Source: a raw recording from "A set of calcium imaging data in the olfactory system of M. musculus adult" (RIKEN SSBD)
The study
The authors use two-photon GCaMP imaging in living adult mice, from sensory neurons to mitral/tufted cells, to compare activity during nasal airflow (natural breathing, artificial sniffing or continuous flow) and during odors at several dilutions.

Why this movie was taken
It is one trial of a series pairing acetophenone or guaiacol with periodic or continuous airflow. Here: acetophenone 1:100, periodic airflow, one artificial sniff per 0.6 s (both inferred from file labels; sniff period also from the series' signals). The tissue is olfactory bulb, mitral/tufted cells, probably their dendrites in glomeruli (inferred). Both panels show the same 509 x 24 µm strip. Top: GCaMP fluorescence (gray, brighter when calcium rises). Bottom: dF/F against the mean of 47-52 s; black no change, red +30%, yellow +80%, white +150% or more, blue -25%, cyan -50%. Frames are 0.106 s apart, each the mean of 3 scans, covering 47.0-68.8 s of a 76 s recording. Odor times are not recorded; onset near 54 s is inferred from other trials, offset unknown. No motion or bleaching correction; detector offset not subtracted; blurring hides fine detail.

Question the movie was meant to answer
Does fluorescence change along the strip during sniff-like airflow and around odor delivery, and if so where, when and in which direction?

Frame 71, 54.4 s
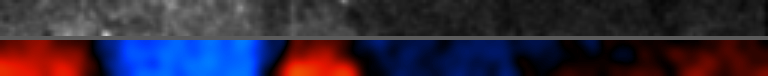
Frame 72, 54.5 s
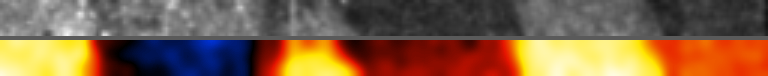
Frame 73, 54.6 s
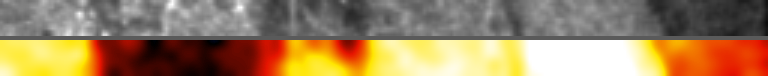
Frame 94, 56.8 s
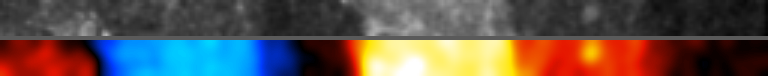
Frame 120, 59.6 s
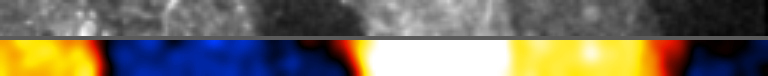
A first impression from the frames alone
The patch is an early odor responder that goes silent during odor, then returns sniff by sniff after presumed offset. Frames: the patch is among the first to respond (54.4 s), is still strong at 55.0 s, fades by 56.3-56.8 s and is mostly below its mean by 58.1 s, while other territories stay fully driven. Its calcium then climbs at matched sniff phase from 63.3 s to about 95% at 68.7 s. Simple adaptation explains the fade but not a second response larger than its late odor response. Established: strongly driven sensory neurons can enter depolarization block, and sensitive neurons tend to fire earlier. Inference: this glomerulus may have the most sensitive input, blocked at 1:100 and released as residual odor falls back into its working range. Release from inhibition or rebound remains possible. The earlier notes list sensory block as one option but do not link it to the early onset and mid-odor silence.

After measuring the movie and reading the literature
Smell-silenced patch revives sniff by sniff after odor
In a mouse's smell center, one patch of nerve-cell processes answered a strong odor at once, fell silent within about two seconds while the odor apparently continued, and came back sniff by sniff a few seconds after its apparent end; with a different odor, a different patch did the same, but neither came back under steady airflow.

The observation is real. With acetophenone and artificial sniffing, patch P brightens with the first odor-laden sniff, holds for about a second, and collapses over the next two. From about 57 to 62 s it lies slightly below its resting level while neighbours remain strongly driven. Then, about three seconds after the inferred odor end, it revives sniff by sniff and is as bright as at onset when the movie stops. The repeat shows the same, about a second earlier: 2 of 2. Drift, saturation, repeated frames, frame averaging and light from neighbours do not account for it.

The other movies tell the most. Under guaiacol P is late and sustained (3 of 3), and left patch L takes over the sequence: early rise, silence, return from about 65 s (2 of 2 with sniff-like airflow). Under acetophenone L is sustained. Transience therefore belongs to the patch-odor pair, not to the patch. P's switch from among the earliest to among the latest favours the first reader's link between strong input and silence. During its guaiacol silence L also loses its airflow signal, as blocked sensory neurons would predict; but sustained responders lose theirs after odor too, and local inhibition could do the same.

The link is not a rule. Only 3 of 6 early patch-odor pairs are silenced, against 0 of 4 late ones, too few to be significant. F is silenced by acetophenone yet never returns within the movie. Both returns are absent under continuous airflow (0 of 2), where P's silence is also incomplete.

The mechanism is untested: odor at the nose, sensory axons and other dilutions were not recorded. Lingering odor is plausible because other territories stay active for seconds after offset. Yet P's returning pulses shift earlier within the sniff, not later as simple falling concentration predicts. L's late pulses fall at the phase of its normal airflow response, so an enhanced airflow response remains a serious rival there.

A further detail: P's return lights a different arrangement of processes from its onset, in both trials, resembling its sustained guaiacol pattern. A similar map appears mid-odor under continuous airflow, so it may mark sustained activity generally.

I favour input silencing and release (0.5), with depolarization block its most specific version (0.3). The nearest paper opened, PMC8059884, already shows odor-specific adapting glutamate input that adapts more at high concentration; late-peaking glomeruli are also known. What is left as new is an onset-sized return after mid-odor silence, swapping patches with odor. The likely source paper could not be read and may plot these traces. Everything comes from one field, probably one mouse.

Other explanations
1. Strong intra- or interglomerular inhibition during odor, then release (0.25). For: non-monotonic mitral/tufted responses at sensitive glomeruli are modelled by inhibition (PMC11908152). Against, weakly: return lags inferred offset by 2-5 s while M is still at about +300%. Inhibition was not manipulated.
2. Post-inhibitory rebound or facilitated airflow response (0.2). For: the return appears in 4 of 4 periodic trials of P-acetophenone and L-guaiacol and 0 of 2 continuous ones; L's late pulses share the phase of its pre-odor airflow signal (-4 then 0 deg in 143; +1 then +4 in 144) at about twice the amplitude. Against: P has almost no airflow signal before odor (amplitude 0.8, against 8 late) and its late phase is about half a cycle from the tuft's airflow signal.
3. Simple adaptation and recovery. It explains the fade; a return to onset size after offset still needs a stimulus, so it needs lingering odor or rival 2.
4. Second odor delivery or leak; motion, focus, bleaching or bleed-through (together 0.05). Other territories do not reactivate, and each odor revives a different patch; checks.

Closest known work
Nearest opened: PMC8059884: glutamate onto mitral/tufted dendrites shows adapting, suppressive and prolonged patterns that change with odor in the same glomerulus; more adaptation and less inhalation coupling at high concentration; suppression mirrored in glutamate. Left as new: onset-sized return seconds after offset. 
PMC6397951 (opened): bulb glomeruli with prolonged calcium after odor and some slow signals peaking long after offset. Same: late peak. Differs: in passages read, no onset response, mid-odor silence, or odor swap.
PMC11908152 (opened): more sensitive mitral/tufted glomeruli are more non-monotonic with concentration, explained by inhibition; authors say the decrease is not rapid adaptation, unlike here.
PMC3578271 (opened): OFF responses in 2% of glomerular regions, 3% of responding cells; transient at offset, juxtaglomerular.
PMC9925048 (opened): locust receptor neurons switch motif, including offset, by odor. Insect sensory neurons.
PMC5890244 (opened): sister cells of the M72 glomerulus differ in timing by ligand; first sniff only.
PMC4585128 (abstract only): habituation reflects reduced peripheral input.
Lecoq 2009, PMC6666444 (not open; known from title and citations in PMC11908152, PMC4672005): peripheral adaptation at high odor concentration.
Only passages around search words were read in each paper.

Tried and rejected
Bleed-through from the tuft or bright middle (predicts no rise); repeated frames and saturation; drift (a first attempt crashed on a software argument, a check, and was rerun). Intrinsically transient patch rejected by guaiacol trials. 'Early means silenced' not supported as a rule (3 of 6 early pairs). 'Silenced means returning' not supported as a rule (2 of 3 pairs). Phase delay expected from falling concentration not found in P. Guaiacol L-R crossover is only suggestive (two similar trials). Ten searches used; no rodent depolarization-block paper found in the open collection.

